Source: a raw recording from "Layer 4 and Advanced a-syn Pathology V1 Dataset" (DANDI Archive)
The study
Alpha-synuclein preformed fibrils, which seed Lewy-like aggregates, were injected into mouse primary visual cortex (V1). Neuronal calcium was then imaged there in living mice, in layer 4 at 3-6 months after injection and, in another mouse line, at a later stage of pathology.

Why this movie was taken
It is one of many recordings collected to follow V1 activity after injection; it was not chosen for what it shows. Live Scnn1a-Cre:GCaMP8s mouse 1152, 3 months after injection; the file does not say whether it received fibrils or was a control. The run is labelled DG, read as drifting gratings; stimulus times are not stored. Two-photon imaging of GCaMP8s, mainly in layer 4 excitatory neurons, which brightens when they fire and does not label aggregates. Left: fluorescence, fixed contrast. Right: dF/F of the same field against each pixel's 30th percentile in this clip, black 0% to white +103%; fine speckle is noise, embossed edges are tissue motion. Raw rate 10 Hz, four frames averaged, so 0.4 s per frame; 150 frames, 0-59.6 s, an excerpt (raw frames 874-1473 of 1500). Rigidly aligned and smoothed; bleaching not corrected. Scale not recorded; the view may be rotated or mirrored.

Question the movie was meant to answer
Which labelled cells change in calcium signal during the visual stimulation run, when, how strongly, and how are their changes related in time?

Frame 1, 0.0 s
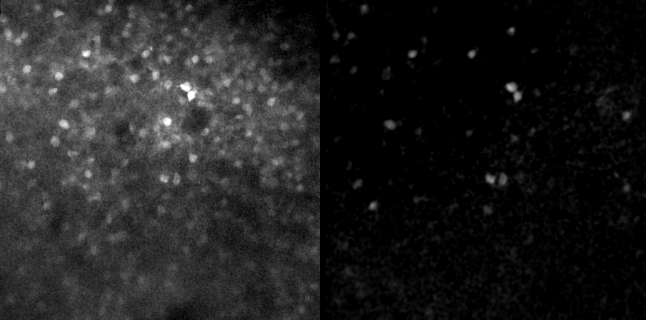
Layer 4 excitatory neurons of V1 are the main thalamic input stage of visual cortex, passing what they receive to one another and on to layer 2/3. In a healthy mouse, many fire preferentially to gratings of a particular orientation, so a changing grating should recruit shifting subsets of cells. Spikes open voltage-gated calcium channels, and GCaMP8s brightens as it binds the calcium. In mouse V1 its signal typically halves about 0.14 s after a stimulus ends (PMC10060165), so at 0.4 s per frame a signal lasting several frames mostly needs new spikes. The study asks whether seeded alpha-synuclein pathology alters this activity, but this animal's treatment is unknown and aggregates are unlabelled.

At the start, the network is sparsely active. Dozens of labelled somata crowd around dark, rounded gaps that are probably blood vessels, yet only a dozen or so stand clearly above their own baseline. The strongest are two touching neurons near the largest gap; a second close pair and several isolated cells are moderately elevated. Neighbours may share input, although touching cells can also share blurred light. One of the brightest somata, beside that same gap, is near baseline in dF/F, so its brightness probably reflects indicator level or resting calcium rather than a current response. The surrounding neuropil is quiet, arguing against a population-wide burst. Whether a grating is on now is unknown.

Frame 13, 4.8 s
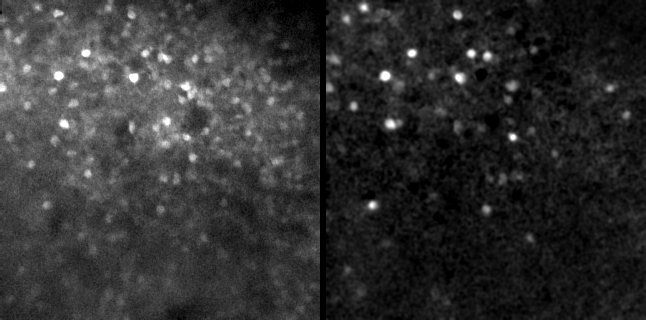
The active subset turns over, and recruitment builds near the end of the interval. A brief lift at 0.4–0.8 s raises many somata together with weak neuropil, and most fall back by 2.0 s. The touching pair beside the largest vessel-like gap then splits: the lower cell drops to baseline by 1.6 s, whereas the upper one dips to about 25% by 2.0 s and recovers to nearly 80% by 3.6 s, so it must fire again. The second close pair has lost about half its signal by 4.8 s. From 2.4–3.2 s other neurons rise in staggered order: a soma at the gap's lower edge, then one in the upper left, a third near that one by 4.0 s, and further strong responders by 4.4–4.8 s. Several reach the top of the dF/F range. A few neurons stay elevated throughout, probably through repeated firing.

This turnover would fit a new grating driving differently tuned cells, but spontaneous activity could also produce it. Neuropil, mostly axons and dendrites, also rises weakly and broadly by 4.8 s, suggesting wider input or arousal.

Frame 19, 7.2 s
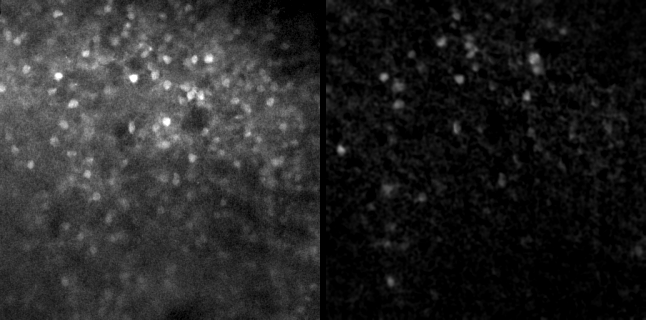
The network goes through a broad rise in neuropil calcium while its earlier somatic responders fall away. From 5.2 to 6.0 s the neuropil lifts across much of the field, most clearly in the densely labelled upper half. By 6.4 s it has dropped on the right and below, while the upper left stays raised until 6.8 s, so the decline is regional rather than a single step. This strengthens the idea of shared synaptic input or arousal. The sharpness of resting somata does not fall during the rise, and most brighten as much as the neuropil around them, which argues against a focus shift as its cause. The bright soma beside the largest gap keeps its fluorescence, at or below its own baseline, and stands out as a dark hole only because the tissue around it brightens.

Most neurons strong at 4.8 s decay at different rates. The one at the gap's lower edge is much reduced by 6.0 s, whereas two upper-left cells stay high until then and remain modestly elevated at 7.2 s, probably because they keep firing. A touching pair in the upper right becomes active at 5.6–6.0 s and persists, followed by a soma near the left edge at 6.4 s and a lower-left one at 6.8 s. By 7.2 s activity is sparse again, with a partly different set of cells.

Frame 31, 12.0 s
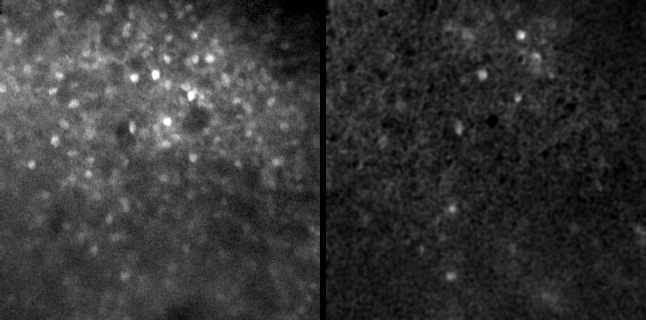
The network runs through a lull, then recruits a new sparse set of neurons, followed by a second broad neuropil rise. Most of the 7.2 s responders, including the left-edge and lower-left somata, have largely faded by 8.0 s. From 8.4 to 8.8 s a cell in the cluster above the largest gap flares and is weaker by 9.6 s, consistent with a short burst of spikes. Around 9.6 s activity becomes regional: a right-side soma and its surrounding neuropil rise together, then fade by 11.2 s, suggesting locally shared input.

A top soma starts rising by 10.4 s and peaks at 11.2 s, when an upper-middle cell and a lower one join it; another lower cell appears by 12.0 s. The upper-right touching pair stays active, with fluctuations.

At 12.0 s neuropil lifts across nearly the whole field while several somata, including the bright one beside the gap, look dark. The bright soma's own fluorescence does not fall, so it looks dark because it is not firing above its baseline while the tissue around it brightens. That fits arousal or widespread input better than a focus shift. The rises alone do not establish a stimulus rhythm.

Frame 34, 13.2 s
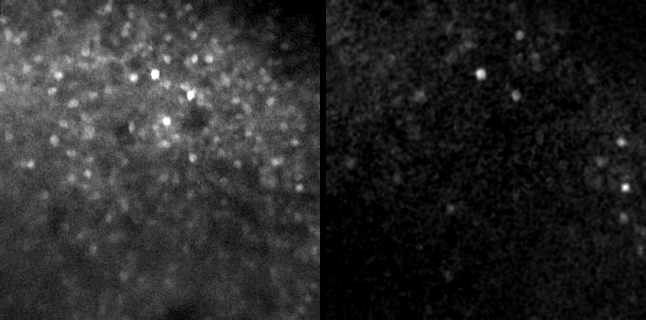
The network leaves its second broad neuropil rise with a changed set of active neurons. Neuropil calcium is still high at 12.4 s, then falls over the next 0.8 s. This graded decline fits shared input or arousal subsiding as calcium clears; resting somata stay as sharp as before, so a focus shift is not needed to explain it.

As the background falls, a group near the right edge comes on. One soma rises at 12.4 s and stays strong, and neighbours above and below it are clearly active by 12.8 s. Their proximity and near-coincidence suggest common input, or excitation among themselves, but the frames cannot separate these. The upper-middle neuron holds steady and then strengthens at 13.2 s against the falling neuropil, so it is probably still firing. The cell above the largest gap also persists. The top soma declines slowly, while the two lower cells and the soma beside the smaller gap largely fade.

The bright soma beside the largest gap shows no response; it loses its "hole" appearance mainly because the surrounding neuropil drops.

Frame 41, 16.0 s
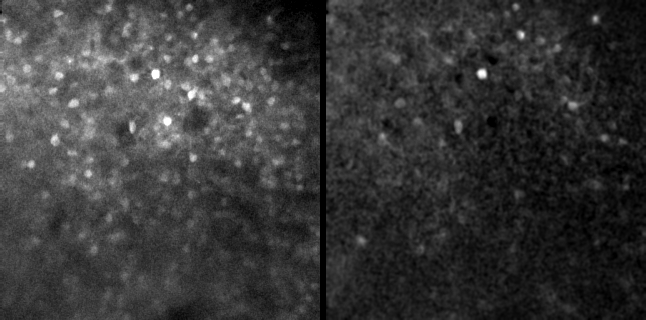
The network passes through a quiet spell, then starts a third broad neuropil rise with another change of active cells. Neuropil calcium reaches a low around 13.6-14.0 s, yet the right-edge group stays active and a neighbouring soma there strengthens at 14.0-14.4 s. Such regional activity without a field-wide rise supports locally shared input or recurrent excitation. The group has largely faded by 15.2 s, as has the cell above the largest gap.

The upper-middle neuron stays strong throughout and intensifies by 16.0 s, so it is probably still firing rather than just clearing calcium slowly.

From 15.6 s, an upper-right soma and another on the right rise; the former strengthens while the latter weakens. By 16.0 s the soma beside the smaller gap, one right of the largest gap and a lower-left one are also up, and neuropil lifts, most in the upper left. The bright soma beside the largest gap again looks dark without losing fluorescence, as expected of a cell that is silent while its surroundings brighten. This marked rise comes about 4 s after the last, whereas that one came about 7 s after the first with only a weaker lift between, so a stimulus rhythm is neither shown nor excluded so far.

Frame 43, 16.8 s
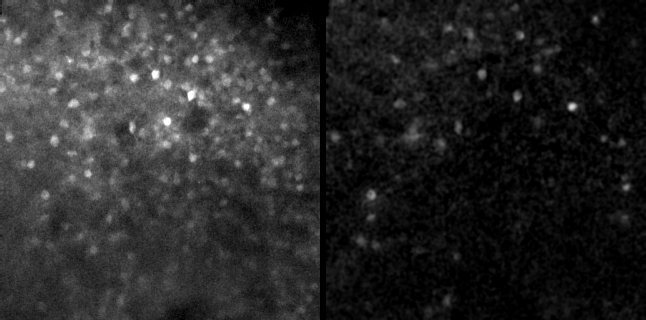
The network ends its third broad neuropil rise while active cells change again. Neuropil calcium spreads further at 16.4 s, then drops abruptly by 16.8 s. Several somata outlast it, so their signals are not just a raised background: the soma right of the largest gap strengthens sharply at 16.4 s and stays strong, and the cell above that gap reappears. A left-edge soma, two neighbouring lower-left cells and one near the right edge also come up at 16.4 s; the upper lower-left cell strengthens by 16.8 s. This spread suggests recruitment through shared input, perhaps a grating or arousal.

The upper-middle neuron loses about a third of its signal by 16.4 s and more than half by 16.8 s, probably because its firing slows. A diffuse patch left of the smaller gap persists, consistent with local neuropil or an out-of-focus cell.

An upper-left soma dips slightly at 16.4 s and recovers at 16.8 s, a change small enough for a brief pause in spikes. The bright soma beside the largest gap looks dark until the neuropil falls, but keeps its fluorescence. Resting somata are as sharp as ever at 16.4 s, so these features fit silent cells in active neuropil better than a focus shift.

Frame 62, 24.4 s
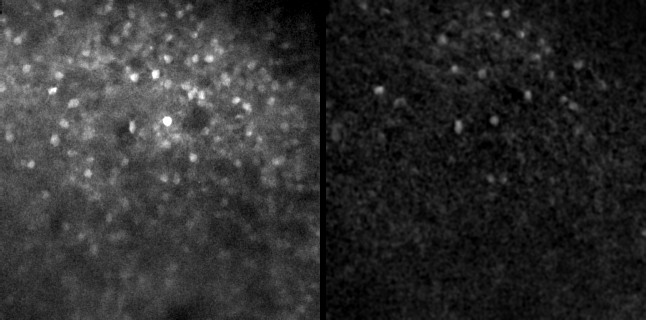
The network falls nearly silent, then rebuilds around a different set of cells, including one that had been quiet until now. By 18.0 s neuropil calcium is low and the lower-left cells have mostly faded; the soma right of the largest gap has also dropped, but it is strong again by 20.8 s, so it resumes firing. At 19.2 s a weak neuropil lift, mostly in the upper half, comes with several upper somata and the one beside the smaller gap.

The bright soma beside the largest gap, near baseline at 19.2 s, begins to rise at 19.6 s and jumps to nearly the display ceiling at 20.0 s. It settles near 60% through 22.8 s and is weak by 24.4 s. The sharp peak and long plateau suggest a burst followed by continued spikes, since this indicator would otherwise clear within a frame or two.

A cell below it responds by 22.0 s; a neighbour is also up at 24.4 s, when an upper-left soma strengthens. Neuropil then lifts weakly and broadly, perhaps from shared input. These staggered onsets fit selective recruitment, but cannot distinguish grating-driven from spontaneous firing.

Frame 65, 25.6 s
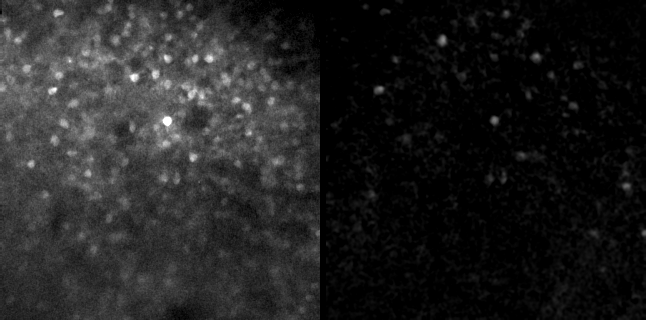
The network's weak, broad neuropil rise subsides while activity passes to a partly different set of neurons. The soma beside the smaller gap stays strong until 24.8 s, loses most of its signal by 25.2 s and is near baseline at 25.6 s, so its firing has probably stopped. Two cells above it and the one above the largest gap also fade.

A soma near the top left strengthens at 24.8 s and remains high, while one at the upper right flares then and declines slowly, consistent with continuing or slowing spikes. The bright soma beside the largest gap holds a moderate signal as the neuropil falls, supporting its own firing. The two cells below it recover slightly at 25.2 s. A right-edge cell appears by 25.2 s, and a faint soma below the gap by 25.6 s.

Another upper-left soma dips and returns, through renewed spikes or a small focus shift. These mixed time courses suggest separate drive to individual cells rather than one synchronized event.

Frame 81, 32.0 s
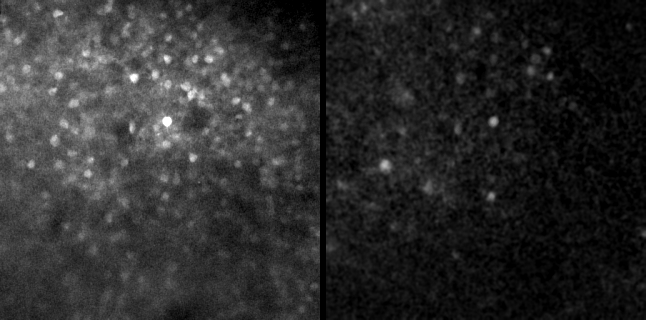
The network stays sparse while a few neurons fire for long stretches and others join at different times. The top-left and upper-left somata largely lose their signals by 26.8 s, so their spiking has probably slowed or stopped. The bright soma beside the largest gap remains active: it dips at 28.8 s and is strong again at 30.0 s, which suggests renewed spikes rather than slow calcium clearance.

A lower-left soma rises from about 26.8 s to over 40% by 28.4 s, falls by half around 30 s, then climbs in two steps to become the strongest responder at 32.0 s. The dip shows separate bouts of spikes rather than one steady build-up of calcium. An upper-right cell is active at 28.8 s, strengthens through 30.8 s and weakens by 32.0 s, when a soma below the largest gap lights up. The soma beside the smaller gap comes and goes, though motion against the vessel edge could contribute.

Neuropil lifts weakly at 27.6 and 32.0 s. The bright soma stays above it both times, as expected now that it is firing, so its earlier "hole" is not a constant feature of these rises.

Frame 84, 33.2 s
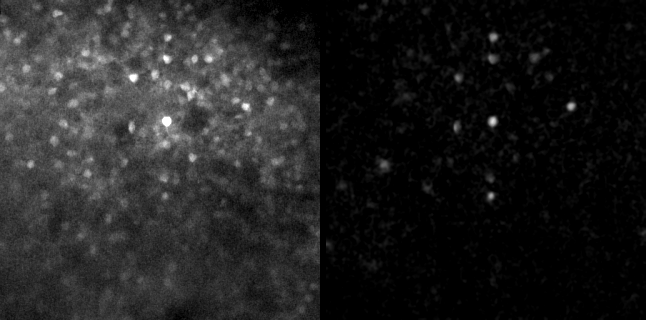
The network hands activity to a new sparse set of neurons while the weak neuropil rise of 32.0 s subsides. A soma right of the largest gap goes from near baseline to strong by 32.4 s and then declines slowly, so it probably fired a burst followed by further spikes. The bright soma beside that gap dips at 32.4 s, then jumps to its strongest level of this interval at 32.8 s and stays high, which supports renewed firing.

At 32.8 s two cells near the top also come up and remain active, the upper one strengthening slightly, while a cell above the smaller gap strengthens. Their close timing suggests shared input, perhaps from a grating. Falling neuropil argues against a field-wide burst, and resting somata do not sharpen at this moment, so these are real responses rather than cells coming into focus.

The lower-left soma fades gradually, consistent with slowing spikes and calcium clearance. The cell below the largest gap stays active, whereas the soma beside the smaller gap peaks near 32.8 s and weakens.

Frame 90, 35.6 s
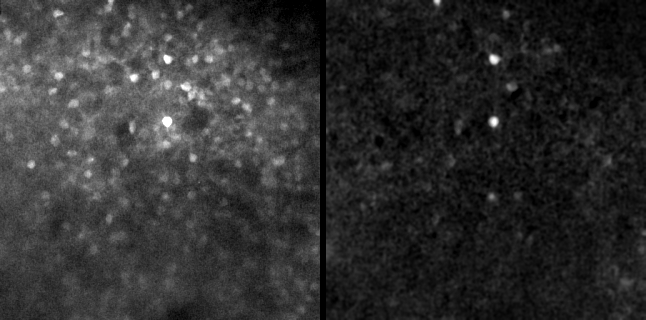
The network narrows to a few persistently firing neurons, then neuropil calcium begins a fourth marked, broad rise. The soma right of the largest gap declines steadily from 33.2 s and is lost by 35.6 s, and the lower-left soma fades slowly. Both fit slowing spikes followed by calcium clearance.

The bright soma beside the gap stays strong throughout, so it is probably still firing. A weak extension beside it at 34.4–34.8 s could be a proximal process or an overlapping neighbour. The two cells near the top, which came on together, now diverge: the upper fades while the lower strengthens to 35.6 s, so any shared input did not keep them coupled. A top-edge soma appears at 34.4 s and remains strong.

At 35.6 s neuropil lifts abruptly across most of the field, consistent with widespread input or arousal. It follows lifts at 24.4, 27.6 and 32.0 s, a spacing of 3–4.5 s, which hints that a repeating stimulus may be driving these rises. A dark spot on the left and an edged signal above the largest gap suggest slight tissue movement, but resting somata stay sharp and the bright soma is not dimmed.

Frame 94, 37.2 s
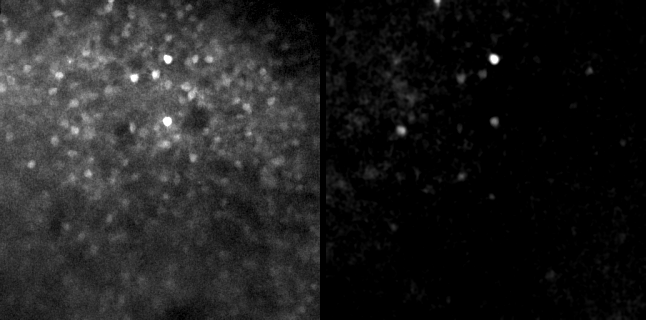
The network comes out of its fourth broad neuropil rise unevenly, while a few new neurons join the long-firing ones. Neuropil calcium falls first on the right from 36.0 s, but the left stays raised through 36.8 s, with diffuse patches there from 36.4 s. By 37.2 s the right is near or below baseline and only the left remains weakly up. That asymmetry suggests regional input outlasting the shared drive, though a tilt or focus shift could contribute.

The lower of the two cells near the top stays at maximum, so it probably keeps firing. The bright soma beside the largest gap drops to about half its level by 36.4 s and slips further by 37.2 s, fitting slowing but continuing spikes. A soma left of the smaller gap appears at 36.8 s and holds its strength. One above that gap builds from 36.0 to 36.8 s, and its neighbour joins at 37.2 s. An upper-right cell peaks briefly at 36.8 s. The soma beside the smaller gap rises, then fades as the others come up. These staggered changes again favour separate drive to individual cells.

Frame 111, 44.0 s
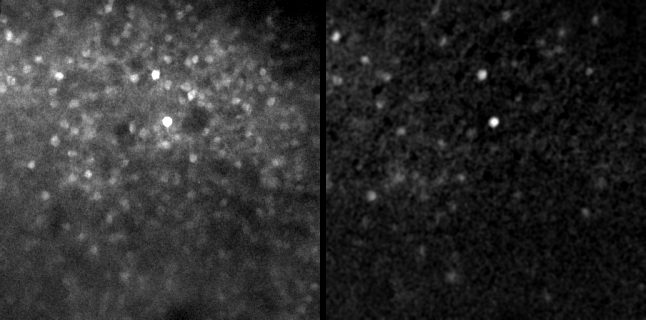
The network reaches its quietest point of this interval, then rebuilds slowly while the bright soma beside the largest gap begins another long firing episode. At 38.4 s the neuropil is near or below baseline almost everywhere and that soma is weak. By 39.6 s it is at maximum and it stays strong to 44.0 s, which probably needs repeated spikes. Its jump far exceeds the weak left-sided neuropil rise, favouring selective drive.

The lower of the two cells near the top loses most of its signal by 39.6 s and is lost by 40.8 s, so its firing has probably stopped; the top-edge soma is gone by 38.4 s. The rightmost cell above the smaller gap fluctuates, dims by 42.8 s and strengthens again at 44.0 s. A soma near the upper-left edge builds from 39.6 s to a strong signal at 42.8 s, although dark spots among nearby cells suggest some tissue shift.

Neuropil is weakly raised at 40.8 s, lower at 41.6 s and raised again from 42.8 s. These modest fluctuations could reflect shared input or focus.

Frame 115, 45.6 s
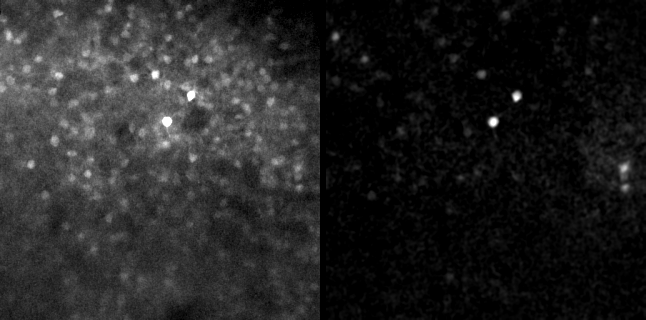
The network's weak, broad neuropil rise subsides while firing concentrates in a few cells and a local group at the right edge. Neuropil calcium falls to near or below baseline over most of the field by 45.6 s, but the cell above the largest gap rises at 44.4 s, reaches the top of the range by 44.8 s and stays strong. The bright soma beside that gap also stays strong, so both are probably firing repeatedly. A faint thread between them from 44.8 s could be an active dendrite, but does not show a connection.

Two right-edge neurons appear at 44.8 s and strengthen to 45.6 s, along with a halo of neuropil. Coming while the rest quiets, this renewed regional activity supports locally shared input or recurrent excitation over a field-wide drive.

The rightmost cell above the smaller gap declines steadily and the lower-left soma nearly disappears, fitting slowing spikes and calcium clearance. The upper-left-edge soma weakens but persists.

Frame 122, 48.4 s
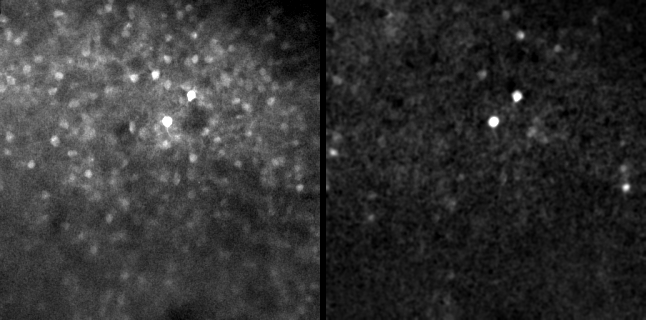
The network stays sparse around the bright soma beside the largest gap, then a broad neuropil rise begins at 48.4 s. That soma remains at the top of the range throughout, so it is probably still firing repeatedly. A thin process leading away from it is also active, most clearly from 46.0 to 48.0 s, and is probably a proximal dendrite loaded with calcium.

The cell above the gap dims by 46.4 s and recovers from 47.2 to 47.6 s, fitting a pause and renewed spikes. Two somata near the top are faint at 47.2 s and stronger together at 47.6 s, perhaps through shared input, but then weaken. A left-edge soma rises by 48.0 s and strengthens.

The right-edge pair peaks around 46.0 s, weakens gradually and has largely faded by 48.0 s with its neuropil halo. Only the lower cell returns strongly at 48.4 s, so the pair is not rigidly coupled. The simultaneous neuropil lift fits wider input or arousal, and resting somata stay sharp. It follows lifts at 40.8 and 44.0 s at a spacing of 3–4.5 s, again hinting at a repeating stimulus.

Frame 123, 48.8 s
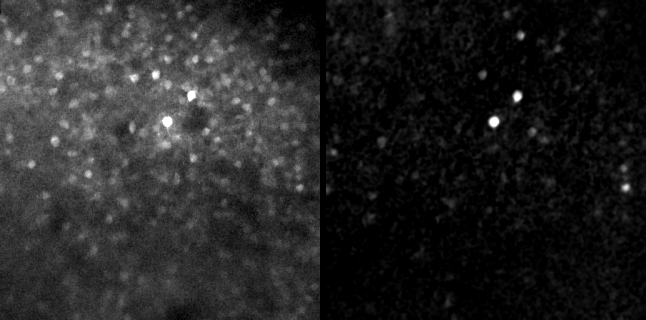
The network's broad neuropil rise ends within one 0.4 s step, leaving activity in the few neurons that already stood out. Neuropil calcium falls to near or below baseline across most of the field. In mouse V1 this indicator's signal typically halves in about 0.14 s once the drive ends (PMC10060165), so brief shared input that stops is enough to explain so complete a drop. Resting somata are no blurrier during the rise than after it, giving no support to a focus shift.

The bright soma beside the largest gap and the cell above that gap stay strong, so both are probably still firing, independently of the wider signal; both are at or near the display ceiling, which hides small changes. The process below the bright soma becomes hard to see.

The lower right-edge neuron stays active, as does a soma near the top, while the left-edge soma dims markedly, fitting slowing spikes and calcium clearance. A few other somata are faintly visible, mainly because the neuropil around them has fallen.

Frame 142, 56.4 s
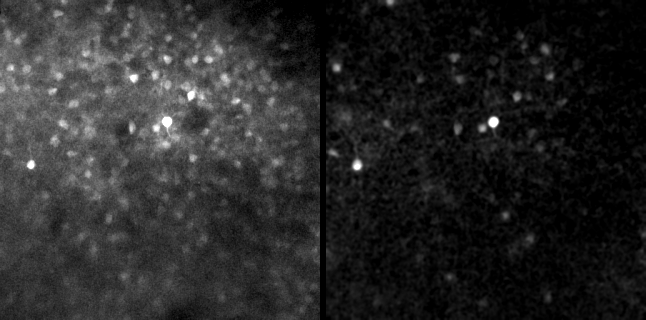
The network falls almost silent, then recruits scattered cells while the bright soma beside the largest gap continues its long episode. At 50.0 s only that soma and the cell above the gap remain strong, and the right-edge neurons have nearly faded. The cell above the gap fluctuates at a high level until 54.4 s, then declines, probably as its firing slows. A near-top soma strengthens by 51.2 s as neuropil lifts weakly, then also fades; another weak broad lift comes at 52.4 s, about 4 s after that of 48.4 s.

By 55.2 s the close neighbour of the bright soma flares, an upper-left-edge cell has risen, and the soma beside the smaller gap has strengthened. The neighbour soon weakens, so its calcium follows its own course despite possible light spill. A lower-left soma builds from about 54.0 s to roughly half the display range, then doubles in one step to the ceiling at 56.4 s, when a thin process, probably a dendrite, is also visible. This suggests moderate firing that turned into a strong burst.

The bright soma has been high since 39.6 s. Repeated spiking is likely; its earlier declines argue against a permanent failure to clear calcium, but the ceiling hides any modulation.

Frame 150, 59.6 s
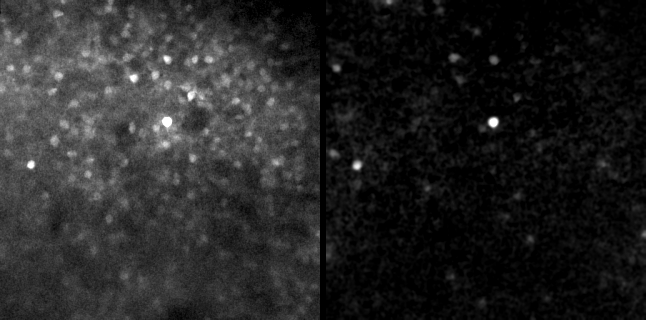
The network ends the clip sparsely active: earlier responders fade, one neuron passes through a shorter response, and two keep strong signals. The soma straight above the bright one, weakly active at 56.4 s, rises to a peak around 58.0–58.4 s and has lost half its signal by 59.6 s, fitting a burst of spikes followed by calcium clearance. The bright soma's close neighbour and the one beside the smaller gap fade, as do most upper-right cells. The lower-left soma declines only slightly, so it probably kept firing after its initial burst, though its process is lost by 56.8 s.

Neuropil lifts broadly at 58.4 s, most on the left, and is largely gone by 59.2 s; an upper-left-edge soma flares with it. Resting somata stay sharp, so shared input or arousal remains the better explanation. The bright soma's process reappears with this lift, but it has also shown when neuropil was low, as at 50.0 s, so it probably follows calcium in that cell's own dendrite. The bright soma stays at the ceiling, about 20 s after this episode began, without any visible link to the neuropil rises.

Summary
Layer 4 excitatory neurons receive thalamic input and excite one another and layer 2/3; GCaMP8s reports their recent spiking as calcium. Throughout, the network stayed sparse, and the active subset kept changing over seconds. Of the touching pair beside the largest vessel-like gap, the lower cell faded by 1.6 s while the upper dipped and recovered by 3.6 s. The upper-middle neuron joined at 11.2 s, intensified by 16.0 s, then weakened. A right-edge group was active around 12.4–14.4 s, and two neurons there at 44.8–47.2 s.

Marked broad neuropil rises came near 5.2–6.0, 12.0, 16.0, 35.6, 48.4 and 58.4 s, with weaker ones between, as at 24.4, 27.6, 32.0, 44.0 and 52.4 s. Together they carry a rhythm of about 4 s, with uneven strength and some off-beat. Resting somata stayed sharp in most rises, arguing against focus shifts as their main cause.

The bright soma beside that gap, near or below baseline early, jumped at 20.0 s, then fluctuated. From 39.6 s to the end it stayed high, probably through repeated spiking. A lower-left soma rose from about 54 s, reached the ceiling at 56.4 s and remained strong at 59.6 s.

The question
Partly answered. The movie shows which somata changed, when, and roughly how strongly: at any moment a small subset rose, several reaching the +103% display ceiling, which hides true peaks. Compare 0.0, 16.0, 32.0, 45.6 and 59.6 s. Most cells followed separate, staggered courses; some rose together, such as the right-edge neurons (12.4–12.8, 44.8 s) and two near-top cells (32.8 s), though that pair later diverged. Beneath this, neuropil calcium followed a period of about 3.95 s, and somatic onsets tended to cluster at the same phase. The same period appears in another grating run from this mouse and, more weakly, in one from a second mouse, but was not detected in two further grating runs or in a spontaneous run from another animal. It therefore probably reflects the stimulus cycle.

Without stimulus times, the movie cannot show which individual responses were grating-driven or orientation-tuned. With treatment unknown and aggregates unlabelled, it says nothing about alpha-synuclein's effect.

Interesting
1. The bright soma changed from little response to about 20 s of high calcium. This could mean sustained firing, hyperexcitability or impaired calcium handling. In another fibril model, cortical neurons were more active while calcium transient kinetics were unchanged (PMC8643497), but this animal's treatment is unknown. The signal is clear; its cause is uncertain. Targeted electrical recording would separate spiking from slow clearance; imaging on later days, then staining the same cell for phosphorylated alpha-synuclein, would test a link to pathology.

2. Right-edge neurons and nearby neuropil became active together at 44.8–45.6 s while most of the field quieted; only the lower cell returned strongly at 48.4 s. This could reflect a local input patch or recurrent excitation. I am moderately confident of the regional activity, less of its cause. Repeated grating trials, or optogenetic stimulation of one cell, would help.

3. Neuropil followed a roughly 4 s rhythm while most somata joined only some cycles. In layer 2/3, neuropil responds to gratings more reliably than neighbouring somata do (PMC5519560), so each grating may drive the shared input while only suitably tuned or excitable cells spike. I am fairly confident of the rhythm, less of its cause. Stimulus timestamps, with pupil size and running, would separate visual drive from arousal.

